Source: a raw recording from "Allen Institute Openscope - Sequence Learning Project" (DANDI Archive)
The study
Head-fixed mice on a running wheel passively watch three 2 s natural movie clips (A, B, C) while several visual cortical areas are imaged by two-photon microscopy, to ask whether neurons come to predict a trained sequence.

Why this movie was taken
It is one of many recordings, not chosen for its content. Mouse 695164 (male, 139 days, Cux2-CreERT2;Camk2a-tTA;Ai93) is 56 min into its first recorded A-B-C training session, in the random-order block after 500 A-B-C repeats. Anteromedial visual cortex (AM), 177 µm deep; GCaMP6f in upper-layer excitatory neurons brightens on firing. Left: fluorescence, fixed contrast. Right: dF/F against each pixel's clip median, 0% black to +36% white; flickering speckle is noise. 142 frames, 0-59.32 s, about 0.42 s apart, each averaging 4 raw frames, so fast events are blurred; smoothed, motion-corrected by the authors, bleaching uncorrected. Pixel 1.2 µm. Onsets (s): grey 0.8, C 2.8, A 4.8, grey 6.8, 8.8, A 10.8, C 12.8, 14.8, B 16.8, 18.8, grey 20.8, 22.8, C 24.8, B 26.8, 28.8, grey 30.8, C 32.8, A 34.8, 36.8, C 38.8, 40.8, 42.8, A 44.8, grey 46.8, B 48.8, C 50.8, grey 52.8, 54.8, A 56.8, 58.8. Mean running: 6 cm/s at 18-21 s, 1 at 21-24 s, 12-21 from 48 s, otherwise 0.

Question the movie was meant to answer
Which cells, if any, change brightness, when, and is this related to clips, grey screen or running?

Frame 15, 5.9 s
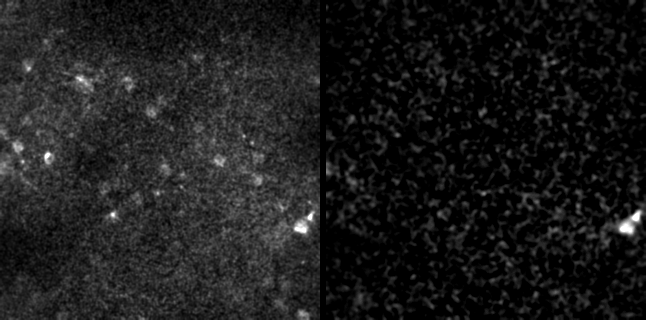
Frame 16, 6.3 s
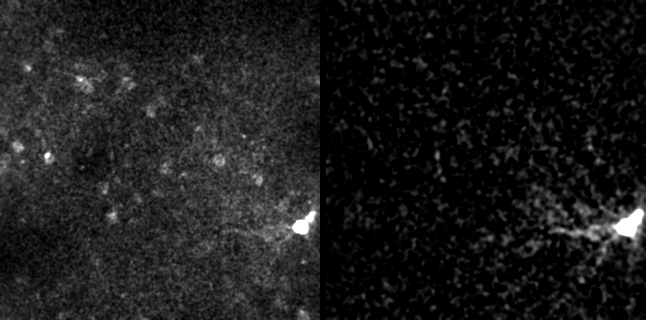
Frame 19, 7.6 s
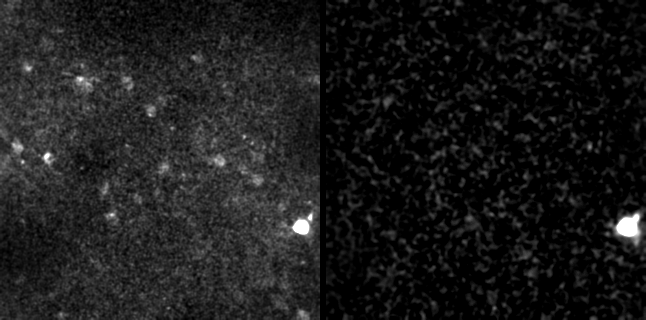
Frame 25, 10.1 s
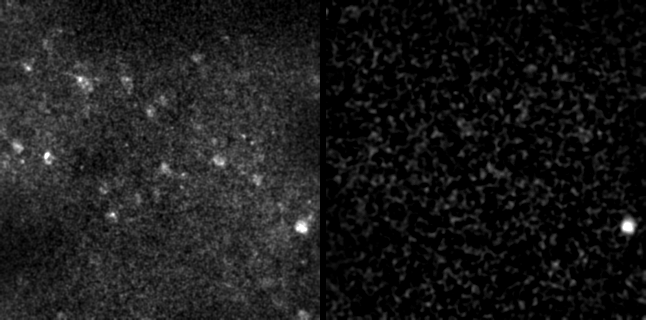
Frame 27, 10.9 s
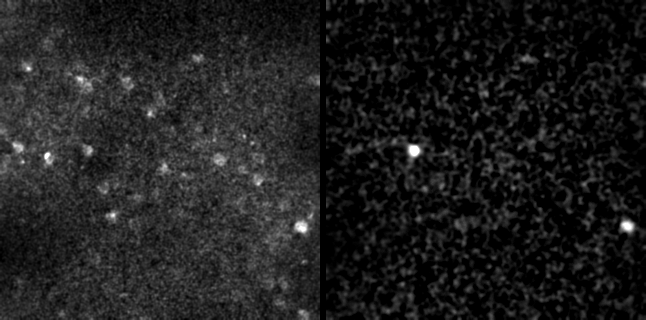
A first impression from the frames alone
One AM neuron brightens in every complete clip A and in no B, C or grey, with a variable delay inside the clip. Seen in frames (with notes): peaks near 5.9, 12.2, 35.3, 38.3, 45.9 and 57.6 s, so six of six complete A clips, at rest and during running. By the summary, all six exceed the other 23 presentations, and the matching cell was A-selective four days later. The peak falls 0.5 to 1.5 s after A onset, which a fixed-latency response to one movie feature does not predict. Inference: the cell may respond to more than one feature of A, or eye position may change when the feature enters its receptive field.

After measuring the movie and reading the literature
A neuron answering two moments of one clip
One nerve cell in a mouse's higher visual cortex peaked highest in all six showings of one film clip and in none of 23 other periods, and its irregular timing is best explained, mainly from a recording four days later, by two fixed moments of the clip whose strengths change from showing to showing.

The neuron is real and strongly selective for clip A in this minute. Cut off at the left edge, it gives a higher peak in 6 of 6 complete A clips than in any of 23 other presentations (AUC 1.0). No circular shift of the trace reaches this (0 of 135), and no other of 86 regions reaches 0.95. Frame movement predicts at most a 0.3% change against peaks of 10-47%. Two limits apply: three of the six responses are only 3.2-4.3 noise units, and in wider regions the weakest A is level with a C clip that follows an A.

The same cell is fully in view four days later. Its six largest responses are again to A, but 4 of 10 A clips give none that is clear. There the order is fixed and the mouse always runs; the random-order main movie, five of six responses at rest, is what ties the cell to A.

The first reader called the delay variable and suggested more than one feature as a cause. The second idea is the better one, though the evidence leans on the later session. Resolved double peaks are seen in 2 of 16 trials, both there; the main movie has none, and taken alone it cannot tell two fixed moments from one event of free delay and width. Over all 16 trials, two fixed moments with free strengths leave residual 96 on 98 points, also when each trial is left out of the timing fit; one event of free delay leaves 244 and one waveform scaled as a whole 377. Simulations that sample the movie at the true frame times show that 0.42 s averaging does not produce the difference (at most 34, observed 281). Both peaks come from the same cell body.

Thus, most likely, the delay changes because the stronger of two moments changes. Seen: two preferred times and strengths that do not scale together, in one cell. Not shown: that the strengths are independent (rho 0.09, interval -0.44 to 0.64). Untested: which features drive the cell and what changes the strengths; eye position, arousal and adaptation are open, since no eye data were available.

Such behaviour is known. V1 neurons answer natural movies with several time-locked episodes whose gains change differently across weeks (PMC8397750; also PMC8397766), and AM-PM units have on average six movie-fields in a 30 s film (PMC10619982). I found no paper from this project. What is left is one AM cell of a known kind, with the change between single showings. Raw-rate traces over all A presentations with pupil and gaze would test it.

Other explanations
One event with truly variable latency (for example eye position changing when a feature enters the receptive field): about 13%. For: not separable in the main movie alone if width is free (37 against 36). Against: 244 against 96 over 16 trials, and two resolved double peaks.
One two-hump waveform scaled up and down as a whole: about 2%. Residual 377 against 96.
Two neurons sharing the ROI: about 3%. Maps coincide when the whole soma is visible; in the cut-off main view this is weaker (0.82).
Edge motion, brightness or registration artefact: under 2%.
Chance pick from many cells: under 1%.
Running: does not explain selectivity. 5 of 6 main-movie A responses come at rest, 1 while running; the later session is all running (metadata), so gain differences between sessions are confounded with running.
Learned prediction or sequence coding: not supported. Responses follow A onset in random order; the later session has fixed order and cannot separate clip from position.
Eye position or arousal as the cause of the changing strengths: open, compatible with the best explanation.

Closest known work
Nearest: PMC8397750 (opened, passages): mouse V1, repeated natural movies. Neurons have several brief 'episodes', precise in time and unstable in gain, and episodes of one neuron vary in different patterns. Same: several fixed moments per cell with gains that do not move together. Different: V1, gain across weeks, no clip-sequence training. Left as new: one AM cell, changes between showings within a minute.
PMC8397766 (opened, passages): V1, 30 s movie, about 2.4 events per neuron; events appear and vanish across sessions; pupil size correlates with trial gain (r 0.31). Different area and time scale.
PMC10619982 (opened, passages): AM-PM units have on average 6.3 movie-fields in a 30 s movie, movie tuning also in immobile mice. Same area group, several fields per cell; spikes; no separate trial gains in the passages read.
PMC10849505 (not opened; abstract): V1 sequence learning and omission responses; loosely related.

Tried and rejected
Rejected: motion or edge artefact, global brightness, neighbour bleed, chance selection; one waveform with one gain. Not claimed: decline of the A response in the later session (4 of 10 trials, A30.9 to A48.9, without a clear response, then return at A54.9; baseline and focus stable), since one run of ten trials cannot separate adaptation from arousal; adaptation of the early event on A-A repeats (n = 1); independence of the two strengths (rho 0.09, wide interval). Came out against: fit from the main movie alone does not carry over (274). Selection of trials above 3 MAD was removed; the result did not depend on it.

